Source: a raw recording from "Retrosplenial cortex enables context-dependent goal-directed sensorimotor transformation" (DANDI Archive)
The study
Thirsty head-fixed mice learn to lick for water after a brief (3 ms) single-whisker deflection, rewarded in only one of two background noises, which alternate every 20 trials. Licking after a 10 ms tone is always rewarded. The authors ask how context changes the flow of cortical activity from sensation to movement.

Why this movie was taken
It is one of many task recordings, not chosen for what it shows. Awake mouse RD055, left dorsal cortex through the cleared skull, widefield; single cells are not resolved. GCaMP6f in layer 2/3 excitatory neurons (line inferred): brighter means more population calcium, but blood volume also alters brightness and no haemodynamic correction was applied here. One dF/F panel, -0.9% (black) to +2.9% (white), relative to each pixel's 25th percentile in the clip. Anterior right, lateral up, midline at bottom; the top right corner is outside the brain. Approximate atlas positions (x, y, % from top left): whisker S1 (36,42), S2 (34,26), auditory (26,18), tongue/jaw M1 (74,52), whisker M1/M2 (70,81), retrosplenial (43,90). 200 frames, 0-29.85 s, 15 raw frames averaged each (0.15 s); pixels 27.8 µm. Brown noise, whisker unrewarded: deflections at 2.9 and 14.8 s (no lick response); tone 25.5 s, first lick ~25.9 s, water. Other movements are not listed.

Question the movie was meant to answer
Does cortical fluorescence change around unrewarded whisker deflections and a rewarded tone, and if so where and when?

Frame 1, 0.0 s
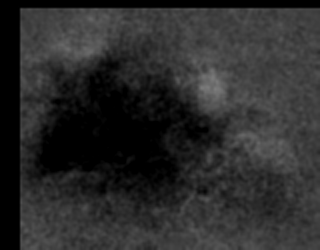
Layer 2/3 excitatory neurons across the left dorsal cortex are being read out as pooled GCaMP6f fluorescence, which rises when calcium enters spiking cells and also reflects their dendrites and axons in the neuropil. From other work, a whisker deflection reaches whisker S1 through brainstem and thalamus, then spreads within tens of milliseconds to S2 and whisker motor cortex, while tongue/jaw motor areas are engaged with licking. The experiment asks whether this route changes when background noise tells the mouse that a deflection earns no water, whereas a tone still does.

No listed stimulus has occurred yet, so this is ongoing activity, and it is uneven. Whisker S1, S2 and the adjoining posterior and medial cortex lie below their own low baseline, many pixels at or under -0.9%, so these populations are probably in a quiet phase. Midline cortex sits near baseline, while modestly raised patches lie near auditory cortex, in lateral cortex between whisker S1 and tongue/jaw M1 (probably orofacial somatosensory), and just anterior to tongue/jaw M1. Increased blood volume, absorbing light after earlier activity, could also darken S1; the faint vessel outlines show that vascular or motion signals remain. One frame cannot separate these.

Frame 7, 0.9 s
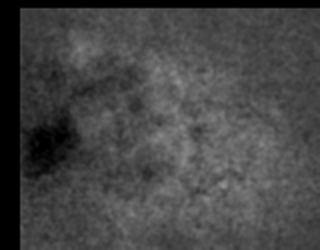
Without any listed stimulus, the cortex leaves its quiet phase, and it does so area by area. Whisker S1 and its neighbours first sink further (0.2 s), then recover mostly between 0.3 and 0.5 s; by 0.9 s S1 and S2 are near baseline, with the anterior part of S1 slightly above. A patch that is probably visual cortex is the last to stay low. Renewed layer 2/3 firing is a likely cause, but speed alone does not prove it: in a GFP control mouse from the same dataset, whose fluorescence ignores calcium, whisker S1 can rise by more than 1% within 0.15 s.

Lateral, probably orofacial, somatosensory cortex and the frontal cortex beside tongue/jaw M1 brighten together while S1 is still low, dip at 0.5 s, form a joined band at 0.6-0.8 s, then fade. Retrosplenial cortex rises modestly at similar times. This paired sensory and motor activation could accompany an unlisted face or jaw movement, or be a spontaneous network fluctuation; these frames cannot tell.

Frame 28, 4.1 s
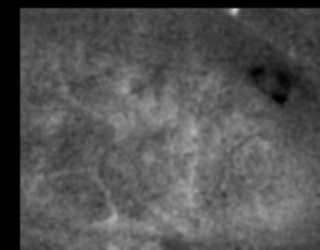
Whisker S1 answers the 2.9 s deflection after an equally strong spontaneous episode of its own. That earlier activation starts in S1 at 1.05 s with no listed deflection, peaks at 1.5 s, and only then recruits a separate lateral-anterior patch, probably orofacial somatosensory cortex, and whisker M1/M2. This order, sensory cortex first, would fit self-generated whisking or facial touch, though spontaneous activity is possible. Posterior medial and limb cortex rise later, at 2.4 s.

The deflection then evokes two compact foci. S2 and S1 start below baseline at 2.85 s, appear at 3.0 s and peak at 3.15 s, having gained about 2.3% and 1.8%, then fade by about 3.6 s, as expected for brief firing read by GCaMP6f. In a GFP control mouse from the same dataset, three unrewarded deflections produce no such foci, so this is probably neuronal. Whisker M1/M2 shows no focus, and orofacial cortex does not fall, although other work found transient orofacial suppression after a whisker cue in trained mice (PMC8285666). Tongue/jaw M1 is modestly raised at 3.6-3.8 s without licking. At 4.1 s, sharp vessel outlines suggest brain motion, so the diffuse brightening is not clearly neuronal.

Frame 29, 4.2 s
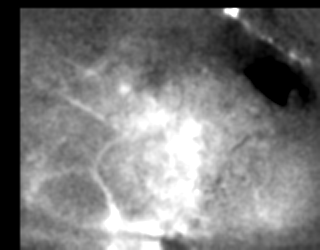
The limb and trunk sensorimotor cortex probably enters a strong burst of activity, about 1.3 s after the unrewarded deflection and so too late to be its direct sensory response. Within 0.15 s, a band anterior and medial to whisker S1, where atlases place limb S1 and adjoining motor cortex, saturates along with a patch at the anterior edge of S1. Whisker S1, S2 and whisker M1/M2 change far less, which argues against a delayed whisker response. A body or limb movement, unlisted here, would fit this pattern.

Such a movement would also shift the brain: vessel outlines sharpen, the brain's edge brightens and the frontal-lateral cortex beside it falls below -0.9%. That drop is therefore not evidence of silencing, and the brightening around a large vessel near retrosplenial cortex is equally doubtful. The band follows no single vessel and was faintly present at 4.1 s, so some of that earlier brightening may have been neuronal onset.

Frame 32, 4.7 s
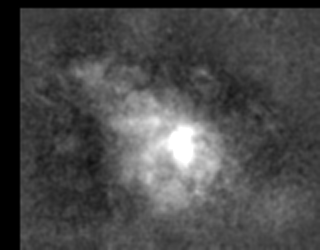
The burst in limb sensorimotor cortex outlasts the brain shift and contracts to a focus anterior and medial to whisker S1, probably forelimb S1 and adjoining motor cortex. By 4.5 s the vessel outlines, the bright midline vessel and the frontal-lateral drop have largely faded, yet this focus remains saturated. It is smaller but still saturated at 4.7 s, with a dimmer lobe, probably hindlimb or trunk cortex, medial to it. That separation strengthens the neuronal reading and confirms that the frontal-lateral drop was mostly motion.

Anterior whisker S1 stays bright until 4.5 s, then weakens, leaving S1 modestly raised along with a small patch near S2 and auditory cortex. Posterior and frontal cortex return close to baseline. Such a decline over a few hundred milliseconds fits GCaMP6f decay as firing subsides; the forelimb focus may last because it started higher or because its neurons keep firing, perhaps during continued paw movement or contact. Display saturation hides which.

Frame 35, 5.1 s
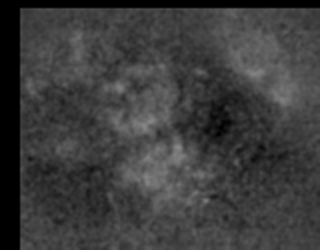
The forelimb population stops its burst, and calcium clears from its layer 2/3 neurons within about half a second. The focus anterior and medial to whisker S1 leaves saturation by 4.8 s, falls steeply through 5.0 s and at 5.1 s is only a faint strip. That pace fits GCaMP6f decay with little new firing, so sustained paw-related activity now seems unlikely beyond about 4.7 s. Whisker S1 and the medial lobe, probably hindlimb or trunk cortex, fade more gently and remain slightly raised. Whisker M1/M2 does not rise.

A new dip begins beside the exhausted focus, between tongue/jaw S1 and tongue/jaw M1, and deepens from 4.8 to 5.1 s. It lies behind and medial to the frontal-lateral spot that motion had darkened at 4.2 s; that spot has recovered and is now slightly raised, so the two drops are different events. In awake mice, blood volume begins to rise less than a second after whisker input (PMC4517464), so absorption by blood following the burst fits the timing. Reduced local firing could add to it.

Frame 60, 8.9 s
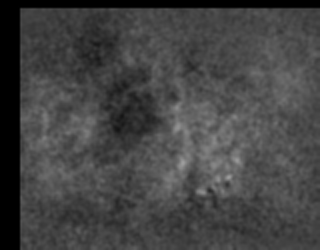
The cortex moves through a series of unlisted regional activations, and several active areas later fall below baseline. The dip beside limb sensorimotor cortex spreads until, at 5.6-6.0 s, its darkest part covers the forelimb area that burst at 4.2-4.7 s. That delay of about a second fits activity-evoked blood volume absorbing light, though recovery by 6.3 s may include firing changes.

Meanwhile compact foci appear near S2 and medial to whisker S1 (5.9-6.2 s), with probable visual cortex raised. Whisker S1 and frontal-lateral cortex brighten at 6.3 s, and whisker and probable orofacial S1 at 6.9 s, perhaps with face or whisker movement. Whisker and orofacial S1 then drop together, and S1 is strongly dark at 7.5 s; at 7.7 s compact whisker S1 and auditory foci switch on anew, without a listed stimulus, while orofacial S1 stays low.

At 8.4-8.7 s probable orofacial S1 and frontal motor cortex around tongue/jaw M1 activate together again, reaching about 1%, and then fade by 8.9 s. Whisker S1 ends slightly below baseline. Without blood correction, these dips are not clear evidence of inhibition.

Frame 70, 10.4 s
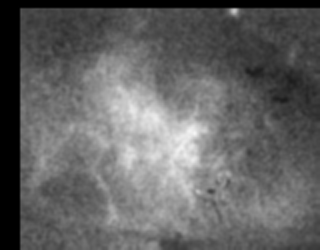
Limb and whisker somatosensory cortex probably enters a second movement-related burst with no listed stimulus. Between 10.1 and 10.4 s, activity jumps across S1 and limb sensorimotor cortex, with peaks in anterior whisker S1, probable forelimb cortex and probable trunk cortex behind it. Whisker S1 takes a larger share than at 4.2 s, so whisking may accompany body movement. Brain motion recurs, with vessel outlines, a bright lateral edge spot and frontal-lateral darkening, but the broad burst follows no single vessel. The weak rise near whisker M1/M2 remains uncertain.

Activity shifts between areas beforehand. Probable orofacial cortex rises at 9.3 s and is joined at 9.5 s by a focus in anterolateral motor cortex (ALM), medial and anterior to tongue/jaw M1; this pairing of oral sensory and motor areas is brief. Probable forelimb or anterior whisker cortex follows at 9.6 s, then S2, S1 and probable visual cortex at 9.9 s. By 10.1 s, S2 and visual foci remain. This could reflect spontaneous fluctuations or movement preparation. Whisker S1 lightens at 9.2 s and dips again at 9.3 s, a small change that either firing or blood could make.

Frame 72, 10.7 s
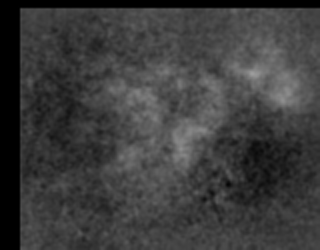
The second sensorimotor burst ends within about 0.3 s and was briefer than the first. At 10.5 s, the broad brightening has gone while anterior whisker S1, probable forelimb and probable trunk cortex stay raised; by 10.7 s these are faint. The surviving foci fit GCaMP6f calcium decaying as layer 2/3 firing stops. Brightness over posterior, midline and frontal cortex vanishes along with many vessel outlines, so motion probably supplied part of it, including the weak rise near whisker M1/M2.

ALM, just anterior and medial to tongue/jaw M1, darkens at 10.5 s and reaches about -0.5% by 10.7 s. This area had been active with orofacial S1 about 1.2 s earlier, so delayed blood volume could contribute as well as reduced firing when the burst ends. More lateral frontal cortex meanwhile brightens, outlasting the motion signature, so orofacial activity is one possible cause; its proximity to the strip darkened by motion at 10.4 s keeps this uncertain.

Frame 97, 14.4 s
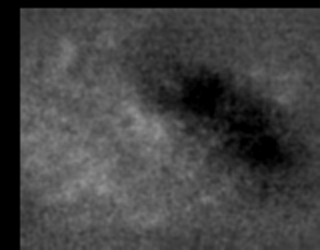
Orofacial sensory cortex and ALM activate as a pair, first briefly and then for about 1.5 s, before both fall below baseline. After short activity in probable trunk or hindlimb S1 and in S2 (11.0-11.3 s), somatosensory cortex darkens, and by 11.9 s a weak band joins probable orofacial S1, tongue/jaw M1 and ALM. It lapses at 12.0-12.3 s, then returns as two foci that reach about 1.9% at 12.8 s. Both weaken around 13.0 s, as probable visual cortex flares for a single moment at 12.9 s, and strengthen again. ALM wanes by 13.8 s, while the orofacial focus stays bright until 14.0 s. Renewed firing fits these repeated rises, perhaps with unlisted jaw, tongue or facial movement.

Between 14.0 and 14.4 s the orofacial signal falls by about 2.6% and the same band goes dark. Blood volume evoked by the activity, reduced firing, or both could cause this. A GFP control mouse from the same dataset shows the same two regions rising and falling together, by up to 2.3% in a similar time, so neither the pairing nor the speed identifies calcium. Its fluctuations are slower overall, however, which favours a calcium share in the rapid rises here. Posterior cortex and whisker S1 are modestly raised, so the deflection due at 14.8 s will reach an uneven baseline.

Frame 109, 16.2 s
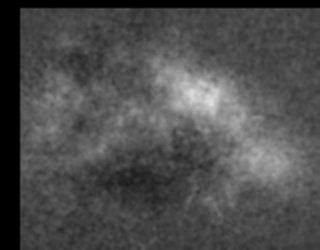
Whisker S1 and S2 respond to the second deflection from a raised starting level. In the moment spanning the 14.8 s stimulus, activity is broad over S1, limb and posterior cortex, too wide to be a whisker response alone. By 15.0 s this has gone and compact S1 and S2 foci stand out, having gained about 1.1% and 0.8% since 14.9 s. As after the 2.9 s deflection, the foci peak about 0.2 s after the stimulus and lie in the same two places, which fits thalamic input reaching S1 and then S2. The added rise is smaller than after the first deflection, although S1 reaches a higher level. Both weaken by 15.3 s, and S1 remains slightly raised beyond 15.6 s. Whisker M1/M2 shows no activation.

ALM and orofacial S1 are dark before the deflection, so that drop is not clearly stimulus-evoked suppression. They recover by 15.3 s; firing and the clearing of extra blood could both contribute.

Orofacial S1 and ALM are only slightly raised at 15.9 s, then jump together to nearly 2% and 1.3% at 16.2 s. Without a lick response, this late pairing suggests another unlisted facial or jaw movement or spontaneous activity.

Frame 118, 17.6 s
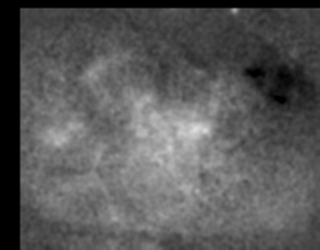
Limb and whisker somatosensory cortex enters a third broad burst, about 2.6 s after the deflection and so too late to be its direct response. The orofacial-frontal pair persists almost until then: orofacial S1 flickers between about 1% and 1.4% from 16.4 to 17.0 s, and ALM peaks late, at 1.8% at 17.0 s. At 17.1 s orofacial S1 drops nearly to baseline while ALM stays near 1%, so the two areas are not rigidly locked; orofacial S1 is partly back at 17.3 s.

A small focus near whisker S1 and a posterior, probably visual, patch stand out at 17.1 s. By 17.4 s activity spans S1 and limb cortex, strongest from anterior whisker S1 towards the forelimb area; at 17.6 s the peak is at the border of probable forelimb and orofacial cortex. Whisking followed by paw or body movement could produce this order, but no behaviour confirms it.

The bright edge spot, vessel outlines and sharply bounded frontal-lateral darkening return at 17.6 s, as in both earlier bursts. This recurrence favours brain motion for that sharp drop and makes the diffuse midline and whisker M1/M2 rise uncertain.

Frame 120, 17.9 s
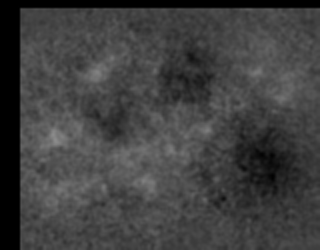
The third sensorimotor burst ends within about 0.3 s, as the second did. At 17.7 s a compact area of anterior whisker S1 and probable forelimb cortex is still raised, but by 17.9 s only a faint forelimb spot remains and part of whisker S1 is slightly below baseline. This fits layer 2/3 firing stopping and GCaMP6f calcium falling. The edge spot, the sharp frontal-lateral drop and the diffuse rise around whisker M1/M2 have all gone by 17.7 s, so they were probably mostly motion.

A different, smoother drop deepens in ALM, while probable orofacial S1 falls to baseline or below. Both regions had been active together until about 17.4 s, with ALM near its strongest at 17.0 s. Blood volume, which lags local activity by about a second, therefore fits this dip, as it may fit the one in the same place after the second burst; a fall in ALM firing when movement ends is possible but not needed to explain it. Patches near auditory cortex and in probable visual cortex persist weakly.

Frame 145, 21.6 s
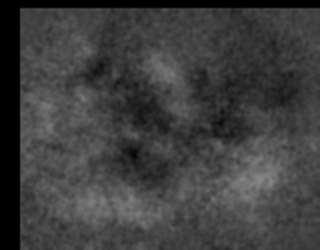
Orofacial sensory and frontal motor cortex activate together again, with no listed stimulus or lick response. By 19.1 s probable orofacial S1 is very bright, with a second focus near ALM, where cortex was dark at 17.9 s; an auditory spot is also raised. The pair weakens from 19.4 s and returns at 20.9 s as a clear focus between tongue/jaw S1 and tongue/jaw M1. Facial or jaw movement remains a guess.

Whisker S1 is deeply dark during the first activation, at 19.2 s. Its second dip begins at 20.9 s and becomes deepest at 21.3 s, when the orofacial signal has already gone, and about a second after S1 itself was raised (1.2% at 20.3 s). Delayed blood volume therefore fits the second dip better than suppression by the orofacial network, and may contribute to the first.

Between them, at 20.4 s, activity rings whisker S1 and peaks in a compact medial focus, probably trunk or hindlimb S1. Frontal-lateral cortex is raised too, but without the vessel outlines or edge spot of brain motion. At 21.3 s retrosplenial and posterior medial cortex brighten. By 21.6 s somatosensory cortex is patchily below baseline, while ALM and posterior medial cortex are modestly raised.

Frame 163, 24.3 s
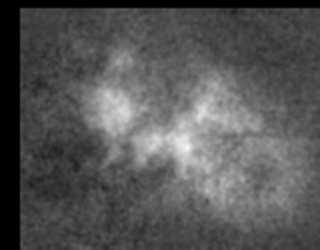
Orofacial, limb and whisker somatosensory cortex take turns and then activate together, with no listed stimulus. Probable orofacial S1 flares at 22.5 s; at 22.8 s activity centres between it and forelimb cortex, and by 22.9 s orofacial cortex has fallen while probable forelimb cortex and a smaller whisker S1 focus are bright. After a lull at 23.4 s, probable visual cortex rises at 23.6-24.2 s. Orofacial S1 joins at 23.9 s while whisker S1 is deeply dark.

Orofacial S1 is still active when whisker S1 switches on: at 24.3 s they stand at about 1.4% and 2%. So this is not simple alternation, and one network does not need to fall silent for the other to fire. S1's switch from dark to bright takes about 0.4 s. Renewed firing explains the rise; whether firing or blood made the preceding dip is unresolved.

At 24.3 s S2, limb cortex, cortex near tongue/jaw M1 and frontal-medial cortex join, perhaps during whisking and body movement. Whisker M1/M2 reaches 1.2% without the edge spot or sharp frontal-lateral darkening of brain motion, making this its most believable activation since 1.5 s. This spontaneous state precedes the tone by 1.2 s.

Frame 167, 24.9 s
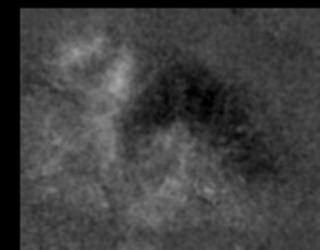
The somatosensory burst ends in stages, and the orofacial-frontal network then drops just before the tone. Probable orofacial S1 and cortex near tongue/jaw M1 lose most of their signal by 24.4 s, while whisker S1 and S2 reach their peak at that moment; they and limb cortex fade by 24.6-24.8 s, as expected when firing stops and GCaMP6f calcium decays. No vessel outlines or edge spot accompany this, so brain motion is an unlikely cause. The orofacial loss, about 1.3% in 0.15 s, resembles that area's earlier abrupt offsets; falling calcium and growing blood absorption may combine.

Between 24.8 and 24.9 s, a smooth dark arc deepens from anterior whisker and orofacial S1 to frontal motor cortex, along the band that repeatedly activated together. It arrives about 0.6 s after that band's activity, so blood volume is a candidate, and a shared pause in firing is another; their speeds overlap, since a GFP control mouse from the same dataset shows drops of about 1% in 0.15 s there. S2 and a patch near auditory cortex are raised, but the tone is still 0.6 s away, so this is not tone-evoked. If the dip persists, tone and lick responses will start from a low baseline.

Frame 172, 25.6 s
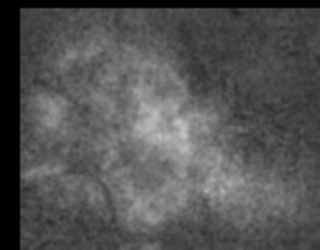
Somatosensory and medial frontal cortex begin a new activation just before the tone, and it spreads as the tone arrives. At 25.4 s a compact focus rises in anterior-lateral S1, at the whisker-orofacial border, with a weaker patch near whisker M1/M2. By 25.5 s both strengthen and activity extends medially; by 25.6 s it peaks in anterior S1 and probable forelimb cortex, with visual and retrosplenial patches also raised. Because the onset precedes the 25.5 s tone, movement or spontaneous activity probably started it; the tone or lick preparation may have added to it. Vessel lines in posterior medial cortex suggest slight motion.

Auditory cortex rises from about 0.1% to 0.6% at 25.6 s, but hardly more than the cortex around it. No auditory focus stands out like the S1 and S2 foci after whisker deflections, and stronger local activity existed there at 24.9 s, so a tone response is not established.

The S1 side of the 24.9 s dip largely recovers by 25.1 s, while orofacial-frontal cortex stays dark into 25.5 s, so the arc was not one uniform event. The frontal side returns near or just above baseline at 25.6 s, bringing tongue/jaw M1 out of its dip before the first lick; renewed firing or clearing blood could do this.

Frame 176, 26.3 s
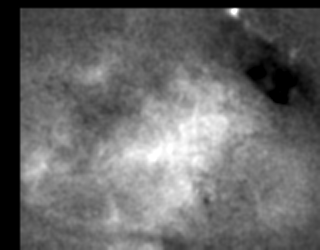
As licking begins, the somatosensory-motor activation grows and changes shape, probably because tongue, jaw and body movements send sensory feedback while motor commands continue. Activity is broad by 25.8 s. At 25.9 s it forms a focus between tongue/jaw S1 and tongue/jaw M1, the areas expected to engage as the tongue moves. By 26.1 s medial somatosensory cortex, probably limb or trunk, saturates, and by 26.3 s both foci join in one band. Whisker S1 falls back behind it, so this is not a whisker-centred response. Tongue/jaw M1 stands at about 1.6% from 25.9 to 26.3 s, its highest level so far, and whisker M1/M2 shows no distinct focus.

The sharp frontal-lateral drop and bright edge spot return around the first lick, then persist. Their match to a known movement strengthens the brain-motion reading of earlier bursts, but also means that part of the nearby tongue/jaw signal could be displacement.

The auditory-S2 region peaks at 25.9-26.1 s, auditory cortex first and S2 just after, then weakens; tone input may contribute, but movement or S2 activation remains possible this late.

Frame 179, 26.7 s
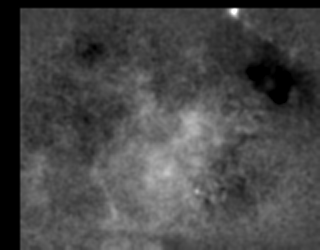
Probable forelimb cortex reaches the peak of the lick-related activation, then the burst collapses even though movement probably continues. At 26.4 s this population, lying between the two earlier foci, saturates. By 26.6 s it has dropped sharply, and by 26.7 s only faint forelimb and probable hindlimb or trunk foci remain. That pace fits a brief surge of firing, perhaps from paw or postural adjustment while drinking, followed by GCaMP6f decay.

The bright edge spot and frontal-lateral drop stay almost unchanged throughout, so the brain is probably still displaced. The burst can therefore end without the motion signature ending, which strengthens its neuronal reading. Tongue/jaw M1 falls to about baseline with mottled vessel texture, and whisker M1/M2 shows no clear activation.

The patch near S2 fades by 26.7 s, while a small spot at auditory cortex drops well below baseline. Delayed blood volume after the tone or reduced firing could explain this dip; one trial cannot decide.

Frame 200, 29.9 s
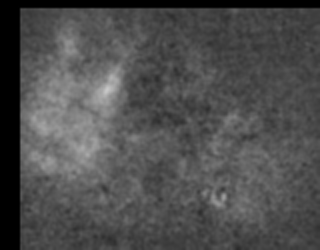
Somatosensory cortex keeps cycling after the first licks, and the blood supply visibly responds. A branching surface vessel between whisker S1 and tongue/jaw M1 darkens gradually from 26.9 s, is darkest at 27.6 s, about 1.2 s after the forelimb peak, and stays dark until about 29.1 s. It deepens while the edge spot fades, so dilation delivering blood to recently active tissue fits better than brain motion; blood volume in awake mouse S1 starts rising within a second of stimulation (PMC4517464).

Auditory cortex climbs out of its dip from 27.5 s and forms a bright focus at 27.8-27.9 s. That is too late for a direct response to the tone; licking sounds or spontaneous firing are possible.

At 28.1-28.2 s the motion signature returns with a broad burst, probably movement-related, making the frontal-medial rise doubtful. Whisker S1 and compact, probably limb or trunk, foci remain at 28.8 s after the motion signature fades, favouring neuronal activity, while probable visual cortex is low. Activity then moves to an oblique S1 band at 29.4 s, while medial limb cortex darkens, and finally to the S1-S2 border and posterior, probably visual, cortex. Whisker M1/M2 shows no clear focus.

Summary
Layer 2/3 excitatory neurons of the left dorsal cortex spend most of this clip in self-generated activity that moves between areas, on top of which each whisker deflection adds a brief, compact S1-S2 response. Whisker S1 and neighbouring cortex begin below baseline (0.0 s) and recover by 0.9 s; S1 then activates spontaneously at 1.1-1.7 s. Two patterns recur. In one, probable limb cortex and whisker S1 burst together (4.2-4.7, 10.1-10.4, 17.4-17.6 s), with signs of brain motion, so body movement is likely. In the other, orofacial S1 and anterolateral motor cortex (ALM) rise as a pair (8.4-8.7, 12.5-14.0, 16.2-17.0, 19.1 s).

The deflections at 2.9 and 14.8 s are followed by S1 and S2 foci that peak about 0.2 s later and fade within about half a second. Activation preceding the 25.5 s tone grows with licking, peaks in probable forelimb cortex at 26.4 s and collapses by 26.7 s. Evoked blood volume probably contributes to dips such as 5.7 s and darkens a surface vessel most at 27.6 s. A GFP control mouse from the same dataset shows fluctuations as large, and falls nearly as fast, without a calcium sensor, so single dips and the orofacial-ALM pairing alone cannot be read as firing. Other work also finds GFP signals comparable to those of activity sensors (PMC12119086).

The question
Yes for the deflections, uncertain for the tone. After the 2.9 s deflection, S2 gains about 2.3% and S1 about 1.8% from below baseline by 3.15 s. After 14.8 s they gain about 0.8% and 1.1% by 15.0 s, on top of a broad earlier rise. The foci lie in the same places both times and have no counterpart at three deflections in the GFP mouse, so a sensory response is well supported. Neither trial shows a whisker M1/M2 focus or a new orofacial drop. Around the tone, auditory cortex rises little more than its surroundings, and somatosensory activity had begun at 25.4 s. The strongest change (25.9-26.4 s) accompanies licking; tongue/jaw M1 reaches its clip maximum, about 1.6%, but motion may contribute. With no rewarded-whisker trials shown, the clip cannot reveal a context effect.

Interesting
1. Whisker S1 and orofacial S1 are sometimes opposed (19.1, 23.9 s) and sometimes active together (1.2, 7.1, 24.3 s), with no consistent overall relation. The mouse may combine whisking and facial movement differently each time, rather than the networks inhibiting each other. Confidence in the variable pairing is good; the cause is a guess. Face video with haemodynamic correction would test it.

2. ALM dips (2.7, 10.7, 14.9, 18.0 s) each follow ALM's own activity within about 1.5 s, and the deepest, near 14.9 s, follows no limb burst. Delayed blood volume is therefore a simple explanation, with reduced firing possible. Confidence is moderate. Electrode recordings with isosbestic imaging would separate these.

3. The two deflections evoke the same S1-S2 pattern from different starting levels, and the added rise is smaller when S1 is already raised. Prior cortical state may limit the increment, but two trials make this very uncertain. Sorting many deflections by pre-stimulus S1 signal and whisker motion, within one context, would test it.

